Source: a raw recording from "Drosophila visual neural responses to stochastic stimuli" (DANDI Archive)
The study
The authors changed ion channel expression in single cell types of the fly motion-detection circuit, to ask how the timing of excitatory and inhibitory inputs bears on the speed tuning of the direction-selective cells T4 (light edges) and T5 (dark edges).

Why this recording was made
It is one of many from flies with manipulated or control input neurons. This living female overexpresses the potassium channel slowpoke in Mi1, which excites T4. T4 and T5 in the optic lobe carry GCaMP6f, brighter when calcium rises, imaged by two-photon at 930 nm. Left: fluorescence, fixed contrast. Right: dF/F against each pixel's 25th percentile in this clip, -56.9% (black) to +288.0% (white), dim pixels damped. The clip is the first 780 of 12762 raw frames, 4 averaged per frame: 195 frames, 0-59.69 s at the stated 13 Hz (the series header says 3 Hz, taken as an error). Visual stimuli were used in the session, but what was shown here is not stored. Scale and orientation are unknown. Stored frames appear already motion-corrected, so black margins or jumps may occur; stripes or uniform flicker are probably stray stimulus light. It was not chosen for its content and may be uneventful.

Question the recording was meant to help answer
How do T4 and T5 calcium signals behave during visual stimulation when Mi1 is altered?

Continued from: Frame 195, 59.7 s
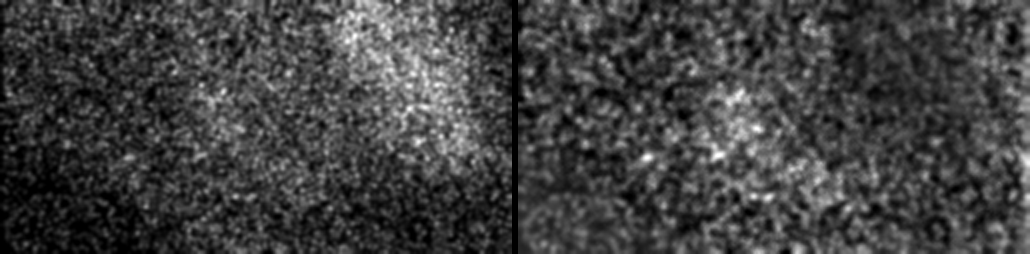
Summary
T4 and T5 detect the direction of light and dark edges. From other work, T4 combines Mi1 and Tm3 excitation with offset inhibition, including Mi4 and CT1. Here Mi1 carries extra slowpoke, which probably shortens its drive to T4.

Two signals run through the clip. One is an even background that rises from about 9, 33 and 57 s and falls from about 21 and 45 s. It adds the same amount to dense neuropil, dim neuropil and unlabelled corner, so it is probably stray stimulus light. The other is local calcium. Waves of T4 or T5 activity cross the dim neuropil at each light change: outward from the dense neuropil at 11.1-13.5 s and, weaker, at 22.8-24.6 s; inward at 33.8-35.7 s and, weaker, at 46.2-48.0 s; and outward again from 59.1 s. Between them the cells rest, in light and in darkness alike. The dense neuropil barely responds and slips sideways only slightly.

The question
The movie shows how the cells behave during stimulation, but not what slowpoke changes. Under rising light, probably bright edges driving T4, the full waves peak at about 3-3.5 times resting fluorescence above rest, with local signals lasting about 0.6 s. Under falling light, probably dark edges driving T5, the peak is about 1.6. So T4 still responds with Mi1 altered. Five other flies, including two Mi1-driver controls, show light changes and waves at nearly the same times, with the direction reversing between the first and second cycles. Bright-edge signals lasted 0.65-0.75 s in those two controls but 0.5-0.9 s in the other two slowpoke flies, and the dark-to-bright ratios overlap, so no difference can be read. Matched planes, more flies and known edge speeds are needed.

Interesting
1. The waves reverse direction between the first and second light cycles. Probably an edge crosses the display one way and then the other, over columns mapped in order. I am confident of the reversal and its link to the light, less so of the exact stimulus. Stimulus records would settle it.

2. Bright-edge waves are roughly twice as strong as dark-edge ones here, and also stronger in the controls. T4 may respond more, or its processes may dominate this plane. Imaging T4 and T5 with separate drivers would distinguish these.

3. The dense neuropil stays bright without a clear wave while its neighbour responds. It could hold processes viewing another part of the visual field, cell bodies, or processes with high resting calcium. The contrast is secure, its cause is not. A structural marker, a depth stack and localised stimuli would tell.

